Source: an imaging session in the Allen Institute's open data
# A still picture, its negative and a restless mouse: visual cortex early in training

When a striped pattern stays on a screen for a minute, one might expect visual cortex to respond briefly and then lose interest. In this mouse it did not. Each of four motionless gratings kept its own set of neurons active for as long as it was shown. When the grating was replaced, the cortex carried something like its photographic negative for about half a minute: the cells that preferred what was presumably the opposite arrangement of black and white bars became mildly active, although that picture was not on the screen. The longer the mouse had looked, the stronger the negative.

These effects could be seen because the mouse was bad at waiting. It tried the water spout about every two and a half seconds, and each try postponed the next change of picture. Gratings that could have changed within seconds stayed up for as long as three minutes. Most tries also came with a pulse of activity across this patch of cortex, on average about as large as the response to a real change.

## The circuit and the experiment

The upper layers of primary visual cortex (V1) combine a description of the image, arriving from the retina through the thalamus, with signals about the animal's movement and arousal. Many V1 neurons prefer edges of one orientation. Some, called simple cells, also care which side of the edge is bright. Others, called complex cells, do not.

The recording covers one hour in one 16-week-old male mouse, in a column of V1 400 µm wide, at eight depths from 40 to 300 µm. That spans layer 1 and layer 2/3 and may reach layer 4. The calcium indicator jGCaMP8s was concentrated in cell bodies and expressed in neurons generally, so the 2,587 cells described here should include unidentified inhibitory cells among an excitatory majority. Activity is given as ΔF/F, the percentage rise in a cell's fluorescence above its resting level. Differences in ΔF/F are called points.

The mouse was in the first stage of a change-detection task in which water has to be earned. A full-screen grating stood still, then turned by 90° with no gap, and a lick within a second brought a reward. An early lick restarted the trial, which happened on 1,419 of 1,501 trials. The hour held only 71 changes, the first five with free water, and gratings lasted from 7 to 181 s (median 39 s). The mouse almost never ran, but it jerked the wheel when it licked.

The four gratings form two pairs, 0° with 180° and 90° with 270°. I call the members of a pair twins. In the published protocol a black–white border lies at the centre of the screen (Front Behav Neurosci 2020, PMC7324787), so twins should share an orientation and have black and white exchanged. This is an inference, since the pictures themselves were not available. Some screen light leaked into the microscope and was subtracted from the cells' signals. Twins leaked different amounts but the two pairs had the same average, as pictures and their negatives should.

## 1. A still grating holds its own cells active for minutes

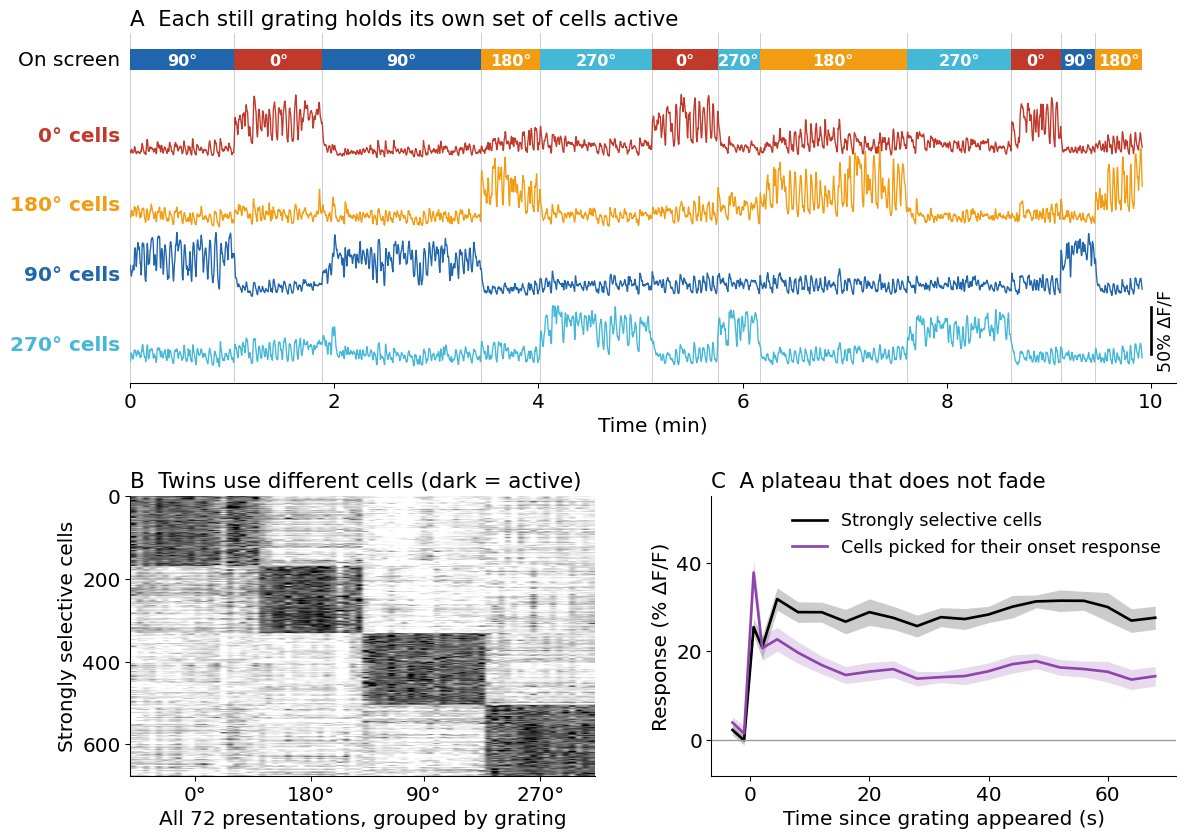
Long after the onset response had passed, 78% of cells still distinguished among the gratings, allowing for slow drift in their brightness. In 676 cells (26%), the identity of the grating explained more than half the variation in activity from one presentation to the next. Shuffling the gratings' labels yielded essentially no such cells. These strongly selective cells divided almost evenly into four sets of 161 to 173, intermingled across the field. A grating's cells began to respond within about 0.1 s of its appearance.

Their response then held. In the 15 presentations longer than 70 s, cells chosen from other presentations stood 29 points above their background at 5–15 s and about 30 points above it at 50–70 s. One second of population activity identified the grating in unseen presentations 97% of the time, against a chance level near 25%. Accuracy was just as high more than a minute after onset.

Adaptation did occur in a partly different population. Cells chosen for a large onset response fell from 38 points in the first second to 15 points at 15–30 s, and then they too levelled off.

The lasting activity depended on much more than orientation. Of the strongly selective cells, 88% distinguished their preferred grating from its twin. The population patterns for 90° and 270° were as far apart as those for perpendicular gratings, and the patterns for 0° and 180° were 84% as far apart. Orientation still counted for something: the twin was the second-best grating for half of these cells, where chance would give a third.

The likely explanation is that the sustained signal is carried by cells resembling simple cells, which report where light and dark fall in their receptive fields. The task asks only whether the orientation has changed, but this cortex holds four nearly separate pictures.

## 2. A departed grating leaves a negative that lasts half a minute

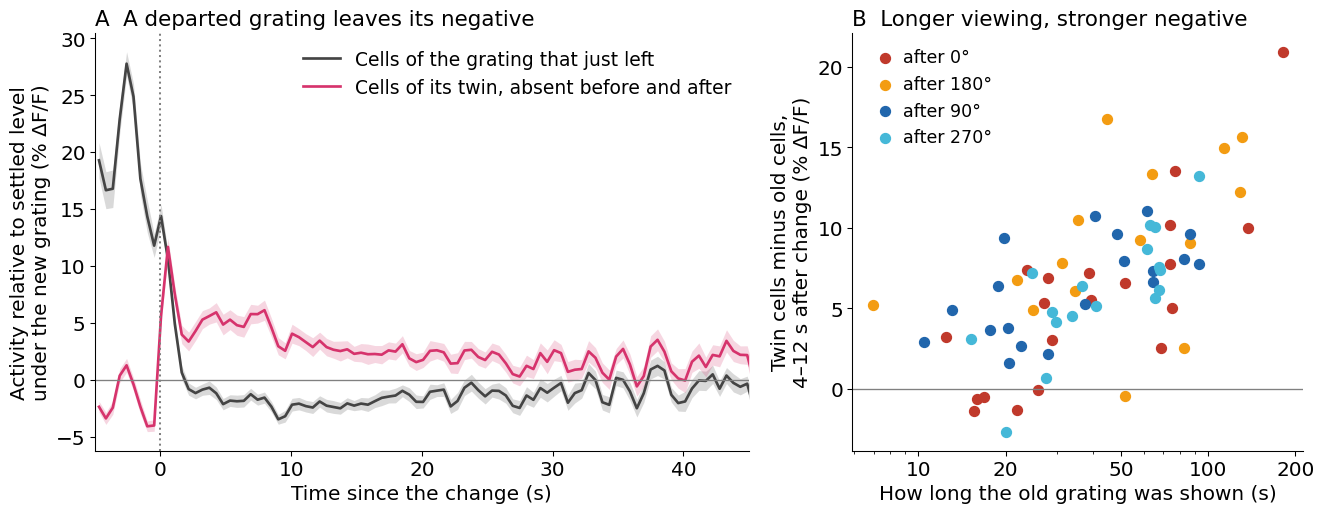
Every change was to a perpendicular grating, which allows a clean test of what the old picture leaves behind. Suppose 0° gives way to 90°. Neither the 0° cells nor the 180° cells now have their preferred picture. If cells merely tire, the 0° cells should dip and the 180° cells should be unaffected. If the whole orientation adapts, both should dip.

Instead, the two sets moved in opposite directions. Each set here contains about 300 cells that favour a grating over its twin. Between 4 and 12 s after a change, the old grating's cells were 2 to 3 points below the level at which they would eventually settle. The twin's cells were 4.5 points above theirs, about a fifth of their response to really seeing the twin. Twin cells exceeded old cells after 64 of the 71 changes, and the effect followed all four gratings.

The imbalance decayed with a time constant of about 25 s (95% interval 21–33 s). It also built up slowly. It averaged 3.3 points after gratings shown for less than 25 s, 6.1 points after 25–60 s, and 9.5 points after more than a minute. The rank correlation with viewing time was 0.65, and it was barely altered by allowing for licking, wheel movement and time in the session.

The past therefore remained legible in the cortex. In 37% of cells, activity 4–12 s after a change depended on which twin had come before. The whole population's pattern picked the right one of the two in 68 of 69 cases at 9–12 s, and in 34 of 43 at 20–30 s. By 30–45 s that broad readout was at chance, although the twin's cells still exceeded the old cells in 28 of 32 cases. Lingering calcium cannot explain this, because it would keep the old cells bright, the opposite of what happened. Nor did the screen's stray light show any ghost of the previous grating.

This is the signature expected of a negative afterimage. Parts of the retina that lay under bright bars lose sensitivity relative to parts under dark bars, so the next picture arrives with a reversed copy of the old one added. Retinal ganglion cells are known to rebound after a stimulus is removed, and whether cortex adds to afterimages is debated (Sci Rep 2017, PMC5253736). My guess is that V1 inherits most of this signal, because the sustained cortical cells showed no decline over the very period in which the negative was building. That argues against their own fatigue as the cause, though it leaves open how they stay level if their input is adapting. Release from inhibition between opposed sets of cortical cells is an alternative. Nothing here shows whether the mouse perceived an afterimage.

## 3. Tries at the spout amplify the picture already there

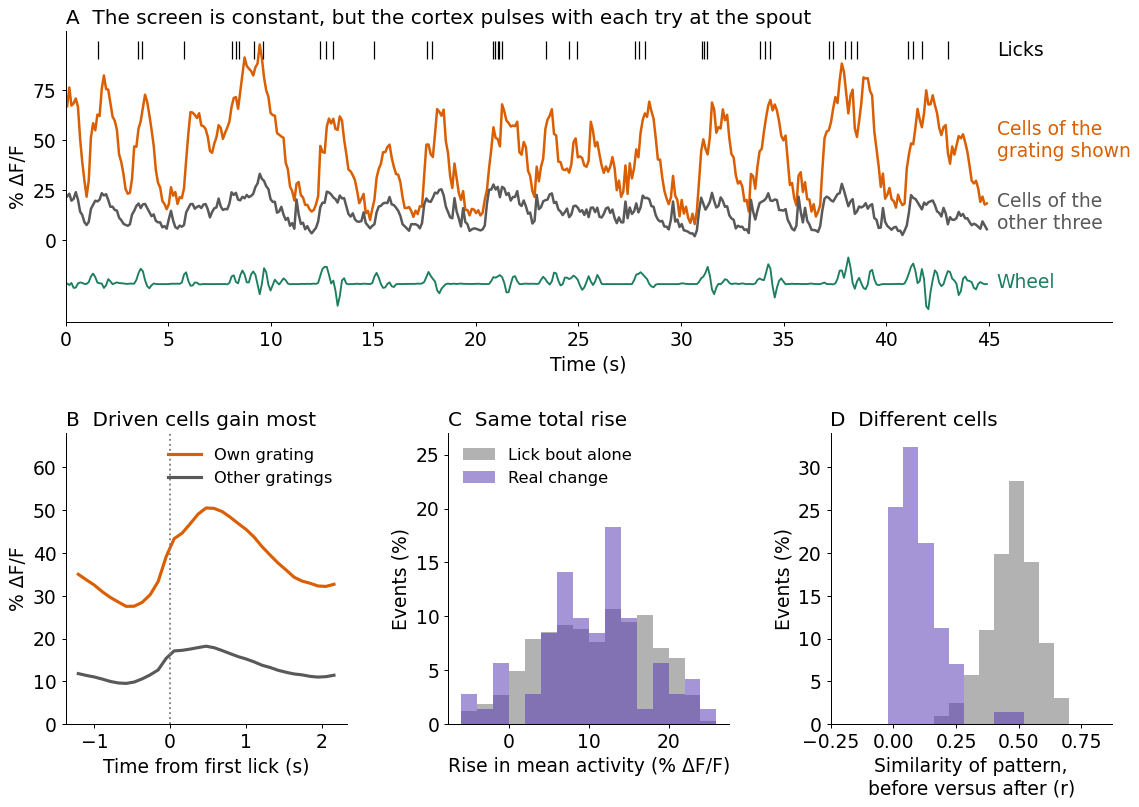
The plateau was steady only on average. Between rewards the mouse produced short bouts, typically two licks and a jerk of the wheel, a median of 2.6 s apart. Across 970 well-separated bouts in front of an unchanging screen, 88% of cells became reliably more active and fewer than 1% became less active. Mean activity rose from 12% to 21% ΔF/F. It began climbing about 0.3 s before the tongue touched the spout and peaked about half a second after.

The pulse was a return to an active level more than a fixed addition. Bouts brought mean activity to about 20% wherever it had started. It rose by 16 points in the quarter of bouts that found the cortex quietest, and by only 1.5 in the quarter that found it most active. Likewise, it rose by 13 points after the stillest pauses and by 3 when the mouse had kept fidgeting on the wheel.

The pulse was not shared equally. A selective cell gained 20 points when its own grating was on the screen and 7 points when another was. About 87% of selective cells showed this asymmetry. The average bout thus widened the gap between driven and undriven cells by a factor of about 1.7. The afterimage was amplified too: in the seconds after a change, bouts lifted the twin's cells by 7.3 points and the old grating's cells by 5.5. The picture did not vanish between pulses, since the grating could still be identified 96% of the time in the quietest moments.

Licking itself does not seem to be the drive. While the mouse drank a reward, at 6.5 licks per second, mean activity was only 16% ΔF/F, close to its average for the hour. The size of the wheel jerk mattered little. The brain did shift briefly with each bout, but the pulse's size was measured after that shift had ended, and the quarter of bouts with the least shift still gave a rise of 7 points, against 9 for the rest. With all the surrounding tissue's glow subtracted, 78% of cells still pulsed.

The pulses probably reflect a cortex that slips into a quieter state when the animal is still and leaves it as an action starts. Locomotion is known to enlarge visual responses in V1 (eLife 2016, PMC5030095) and already in the thalamus (Nat Commun 2018, PMC6242985). Here a similar gain came and went every few seconds in a nearly stationary animal.

The eyes may also contribute. Head-fixed mice make mostly horizontal eye movements, coupled to attempted head movements (eLife 2021, PMC8747496), and such movements would refresh the retinal image of vertical bars most. Pulses were indeed larger on the presumably vertical 0° and 180° gratings, at about 10 points, than on the other pair, at 7. No eye measurements were available, so gain and retinal refreshment cannot be separated. Either could help keep a still picture from fading.

## 4. A real change alters which cells fire more than how much they fire

Averaged over the first second, a change of grating, together with the licking that followed, raised mean activity by 10.9 points. A lick bout after a similarly long pause, with no change on the screen, raised it by 10.8 points. On single events, total fluorescence told the two apart no better than chance. Spiking estimated from the fluorescence was about a fifth higher after a change, too little to separate them reliably.

The identity of the active cells separated them almost perfectly. The patterns before and after a lick bout had a median correlation of 0.48, whereas those before and after a change correlated at 0.08. Given one event of each kind, the change had the lower correlation 99% of the time. A downstream area that simply summed this patch of V1 over a second would often confuse the mouse's own actions with events in the world. One that noticed newly active cells would not.

The mouse's behaviour mixed habit with vision. It earned water on 65 of 66 test changes, but it also licked on 8 of 11 sham changes. Changes came only after a pause of about 2.6 s or more, when the next lick was nearly due anyway. Its rhythm alone predicts a lick within a second on about 49 of the 66 trials. Yet it did use the screen: it licked within half a second on 61 trials, where the rhythm predicts 37. At this stage the animal could evidently detect the change and had not yet learned to hold back.

## 5. The picture is strongest in the deeper planes, and a slower signal lies near the surface

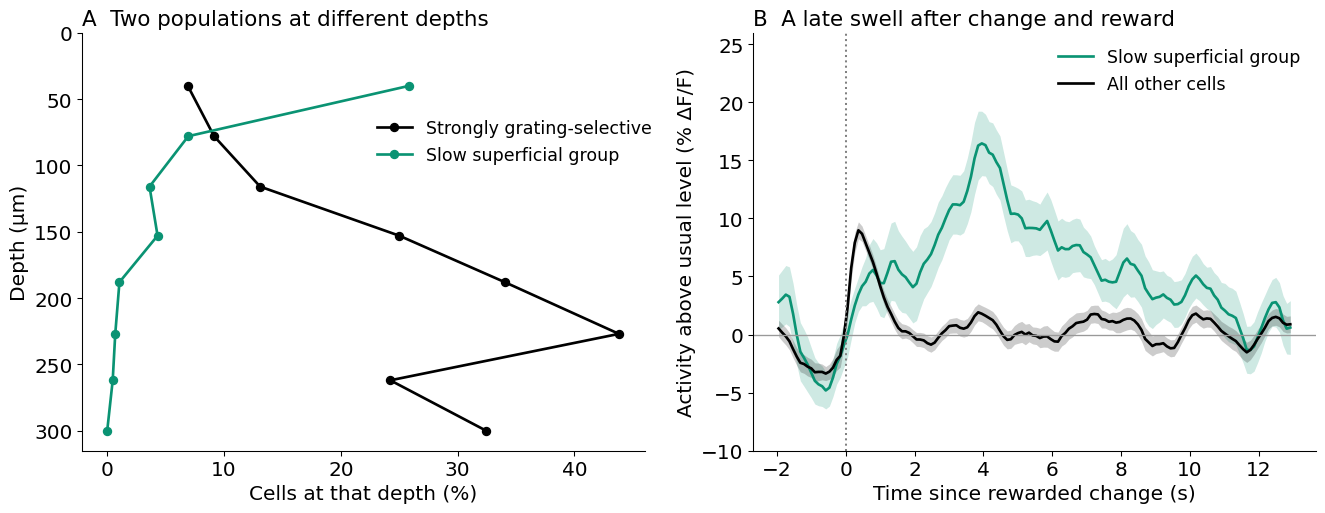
Strongly selective cells made up 7% of cells at 40 µm, 9% at 78 µm and 44% at 227 µm, with 24–32% in the two deepest planes. Signal quality does not account for the gradient. Among cells with similar signal-to-noise ratios, 10% were strongly selective in the top three planes and 37% at 188–227 µm. The lick pulse also grew with depth, from 4 points at 78 µm to 12 at 262 µm, before easing to 9 at 300 µm. Closer access to thalamic and layer 4 input is a plausible reason for both trends.

Near the surface, a group of about 74 cells rose and fell together. It included 15 of the 58 cells at 40 µm and none of the 262 at 300 µm, with most members in upper layer 2/3. Only five were strongly selective for a grating. The group's boundaries are soft, but its coherence was reproducible. Identified in the first half hour, its members had an average pairwise correlation of 0.34 in the second, against 0.06 for cells in general.

The rest of the cortex peaked 0.4 s after a change. This group peaked at about 4 s, roughly when drinking ended. It averaged 11 points above its usual level from 3 to 7 s, and was raised after 37 of the 42 changes in the second half hour. The group also pulsed with ordinary lick bouts, and that response predicts about half of the swell, though with a peak 2 s too early. Its largest surge came when the last grating disappeared, which brought no water, but surges nearly as large arose in front of an unchanging screen.

These cells may report arousal. Layer 1 neurons are inhibitory, and superficial chandelier interneurons are known to be synchronous, weakly selective and driven by arousing events (eLife 2024, PMC10963032). Layer 1 and VIP interneurons are other candidates. Any such identity is a guess, and because nearly every change was rewarded, the roles of change, reward and drinking cannot be separated.

## 6. Over the hour the picture persists and the pulses shrink unevenly

The selective cells' preference for their own grating measured 26, 30 and 25 points in successive thirds of the session. Of the cells that were strongly selective in the first 20 minutes, 77% had the same best grating in the last 20. The detailed pattern drifted modestly. Two presentations of one grating correlated at 0.53 when less than ten minutes apart and at 0.41 when more than 40 minutes apart. Slow shifts of gaze could produce this in cells so sensitive to bar position, so it need not reflect learning.

The lick pulse, meanwhile, fell from 9.5 points in the first quarter hour to 6.6 in the last, although the wheel jerks did not weaken. Part of that fall reflects the pictures, because the 90° and 270° gratings, which carry smaller pulses, went from 35% of screen time to 59%. Grating for grating the decline was about 20%, and with so few presentations even that is uncertain. Pulses fell from 7.9 to 5.0 points on that pair but only from 9.8 to 9.1 on the other. Waning thirst could contribute, but would not by itself explain why one pair was spared.

## 7. Few cells stand apart, and a blank screen says little

Only 346 cells (13%) showed no detectable sign of the current grating, the previous grating or a change. Even among these, 79% pulsed with lick bouts, typically by about 3 points. Just 70 cells, under 3% of the total, followed none of these things, and their signal-to-noise ratio was half the typical value. Most neurons that ignored these four pictures were therefore still weakly tied to the animal's actions. The sample favours active cells, so truly silent neurons may be missing.

The screen held no grating, and was presumably blank, for only 20 s at each end of the session. In those periods, cells that shared a preferred grating were barely more correlated than cells that did not (0.004 against about zero, apart from the fluctuation common to all). But they reached only about 0.01 during a still grating, so this leaves open whether the four sets assemble on their own.

The first four lick bouts on the blank screen found the cortex quiet and gave nearly full-sized pulses, so a pulse does not seem to need a grating. The other nine gave none on average, but they began with activity already near 15%, where bouts added only about 4 points even on a grating.

## What this cortex was representing

In this one mouse, the activity of upper V1 at any moment reflected the bars now on the screen, a reversed trace of the bars seen over the previous minute or so, and how recently the animal had begun a try at the spout. The two pictures set which cells were active, and the animal's own rhythm largely set how strongly. Whether the pulses disappear as the mouse learns to wait, and whether a still picture would then fade, are questions for later sessions.

